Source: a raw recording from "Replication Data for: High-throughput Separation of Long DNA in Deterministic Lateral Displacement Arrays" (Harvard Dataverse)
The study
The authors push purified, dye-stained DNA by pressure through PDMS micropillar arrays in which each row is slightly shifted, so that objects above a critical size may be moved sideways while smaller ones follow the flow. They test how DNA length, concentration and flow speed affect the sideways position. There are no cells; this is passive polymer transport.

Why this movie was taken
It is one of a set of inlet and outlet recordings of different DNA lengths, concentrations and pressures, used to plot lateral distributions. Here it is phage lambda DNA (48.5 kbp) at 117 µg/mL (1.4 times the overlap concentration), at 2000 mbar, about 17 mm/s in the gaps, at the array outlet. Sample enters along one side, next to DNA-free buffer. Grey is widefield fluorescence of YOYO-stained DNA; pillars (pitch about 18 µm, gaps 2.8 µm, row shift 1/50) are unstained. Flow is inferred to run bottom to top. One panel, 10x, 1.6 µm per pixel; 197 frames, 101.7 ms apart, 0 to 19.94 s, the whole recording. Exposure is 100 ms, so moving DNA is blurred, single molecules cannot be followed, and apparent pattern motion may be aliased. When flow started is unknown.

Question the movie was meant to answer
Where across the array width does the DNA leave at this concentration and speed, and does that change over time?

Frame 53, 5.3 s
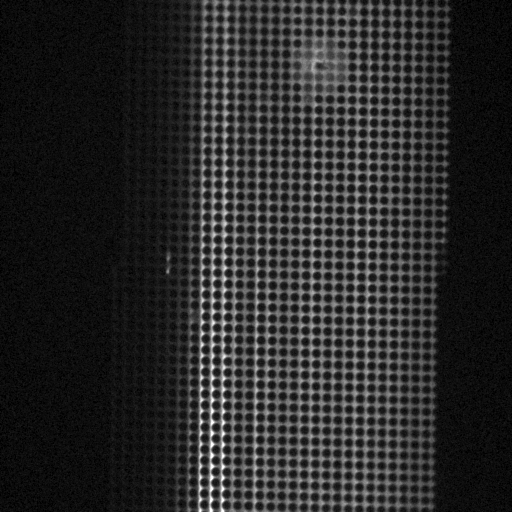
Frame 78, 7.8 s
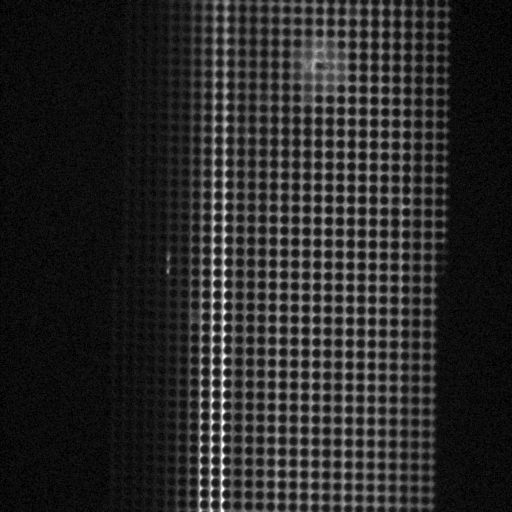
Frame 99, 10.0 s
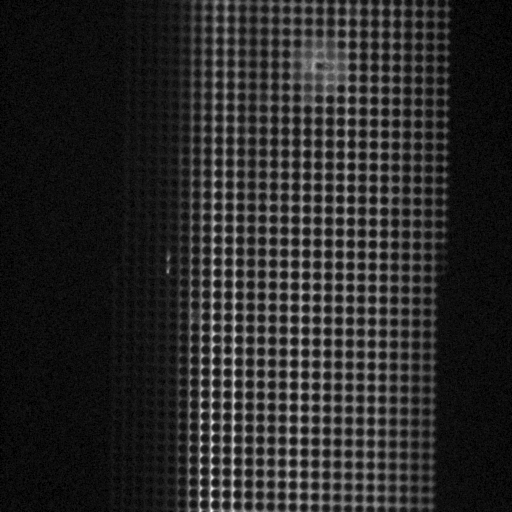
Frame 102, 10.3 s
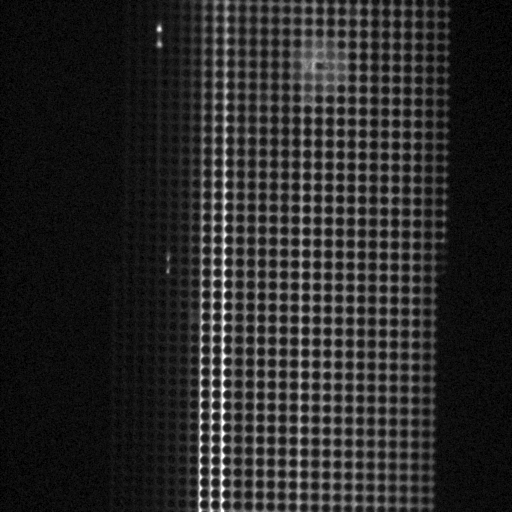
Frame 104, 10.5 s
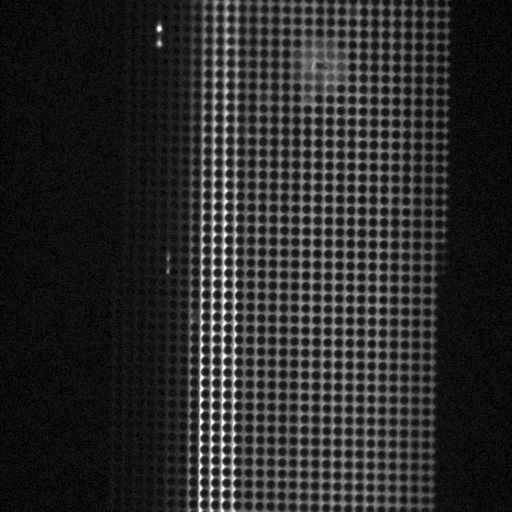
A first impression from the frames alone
A DNA-poor stripe flanks the border and comes and goes, as if the stream alternately focuses and relaxes. Seen: when the border is sharp (about 4.0-4.5, 9.7, 14.8 and 18.7 s), several lanes just inside it are darker than the deeper plateau. The stripe is nearly filled at 10.0 and 19.8 s, when border contrast falls or a border lane empties. Established: at low Reynolds number a passive, non-interacting solute carried from a uniform inlet should not develop a peak next to a trough. Inference: DNA from these inner lanes is moved outward and piles up at the sample-buffer boundary, where bumping or polymer stress changes as concentration drops. The border would then be partly made by the array from its neighbours, and the process switches on and off within tenths of a second. Not every border change has a matching exchange (2.4 and 12.9 s do not), so uneven supply also contributes. A standing peak and trough that breathe are not explained by the background.

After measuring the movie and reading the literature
Dark stripe beside DNA border shows no exchange
In one recording of a fast, concentrated DNA stream, the lanes just inside the bright edge are dimmer than the middle, but they do not darken when the edge brightens, and a slower recording of the same field has the same slope there, so nothing seen shows the edge taking DNA from them.

Long DNA driven quickly through a pillar array can be pushed sideways, and at high concentration the molecules also affect each other and the flow. The first reader saw a dark stripe just inside the bright edge, thought it came and went, and proposed that the edge fills by draining the stripe. The best control, dilute DNA at the same pressure, was not available, and there is one movie per condition.

The dim stripe is seen. Three lanes inside the border average 87% of the plateau and lie below it in 196 of 197 frames. Clipping does not explain it.

Breathing tied to the border is not seen. Patches of DNA do pass: upper and lower halves of the field vary together (r 0.73). But the stripe varies about as much as other inner lanes, its relative variation being only slightly the largest, and the same lanes vary more at 500 mbar, where there is no strong border peak. Five of seven cited moments agree as single frames, yet two of these reverse 0.1 s later, and 14.8 s is opposite. If DNA moved between stripe and border, one should fall as the other rises. The correlation is instead zero to positive (+0.13 raw, +0.37 smoothed), with no negative delay. A slow synthetic exchange of 6% of the stripe's signal would have been detected, 4% would not. Faster exchange could be blurred out. The reader's own refutation criterion is met within that limit.

The 500 mbar movie of the same field has the same interior slope. The trough-to-plateau comparison between the two is 1.01 (95% 0.99-1.03), 1.02 in upper rows and 1.01 without gamma correction. What differs is the border, which gains about 2.3 plateau-lanes of signal. So the dip is what remains when a narrow ridge stands on a shared slope. Whether that slope is lighting or DNA is untested, as is the cause of the ridge. An even drain of the whole interior, or a weak trough already present at 500 mbar, is not excluded, and the ridge's DNA must come from somewhere.

The border's own changes look like pulsing load plus slight sideways wander: its flanks vary in antiphase (r -0.32) and its second variance component resembles a lateral shift (overlap 0.87). A viscoelastic origin is inference.

The nearest paper is the source itself: its Fig. 3B caption reports an additional peak for this sample at 8.4 and 17 mm/s, and it describes undulating T4 streams. Later papers from the group describe DNA waves. None of the passages read reports a breathing trough. What is left is a reported peak beside a dip with no evidence of selective depletion, so interest is low.

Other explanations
1. Breathing focusing mode (DNA moves from inner lanes to border and back). For: 5 of 7 cited single frames agree. Against: covariance zero to positive, same shape at 500 mbar, larger fluctuation at 500 mbar. Exchange below about 6% of trough signal, or averaged within the 100 ms exposure, is not excluded. About 0.05.
2. Steady upstream depletion feeding the border, not breathing. For: 2.3 lane units of border excess need a source. Against: no selective trough depletion. Survives if the drain is even across the interior, or if the 500 mbar stream has a similar weak trough. About 0.15.
3. Uneven supply or pulsing plus edge wander. Fits slow border change, antiphase flanks and border-plateau r +0.24; accepted as the likeliest account of the time variation, cause untested.
4. Lighting or profile shoulder plus border peak makes the dip. Fits the identical shoulder; lighting and DNA gradient cannot be separated without a flat field. Part of the favoured account.
5. Clipping, duplicated frames or gamma. Trough unclipped, no duplicates, same result without gamma. Rejected.

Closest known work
Nearest: PMC9611613 (opened, main text): same dataset and condition; reports the additional outlet peak, and unstable streams for T4. Left over after it: only the explicit dip and the negative covariance test, neither of which supports a new effect.
PMC10603618 (opened, passages): DNA waves with cyclic concentration variation and DNA-depleted dead zones around pillars; the passages read do not describe a standing border peak and trough.
PMC10893274 (opened, passages): waves at 400 ug/mL lambda DNA in other array geometries; says waves interfere with DLD sorting; no border trough in the passages read.
PMC5827740 (opened, passages): fluid elasticity shifts DLD critical particle size; differs in tracking particles, not the polymer.
PMC6473764 (not opened, search abstract only): stress-induced migration in a model contraction flow; a lead for rival 2.

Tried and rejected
Border-trough covariance raw, smoothed, partialled, normalised and lagged: no significant negative value. Event averages at extreme border frames: nothing. Single pairs across the border flank are negative (lanes 7-11; smoothed 5-7 vs 11), read as edge wander. Border centroid vs trough r 0.07. Upper rows and uncorrected gamma as checks: same answer. Positive control: exchange seen at 6%, missed at 4%. Searches found DNA waves but no border trough.

Could the processing have made it? Movie frames are consecutive and the whole recording was used, so excerpting did not; the 500 mbar comparison is a middle excerpt. Widefield depth and 100 ms blur mix all heights and roughly a millimetre of flow, so fast or depth-limited exchange may be averaged away, and patches passing through single lanes can look like filling and emptying in sparse stills.

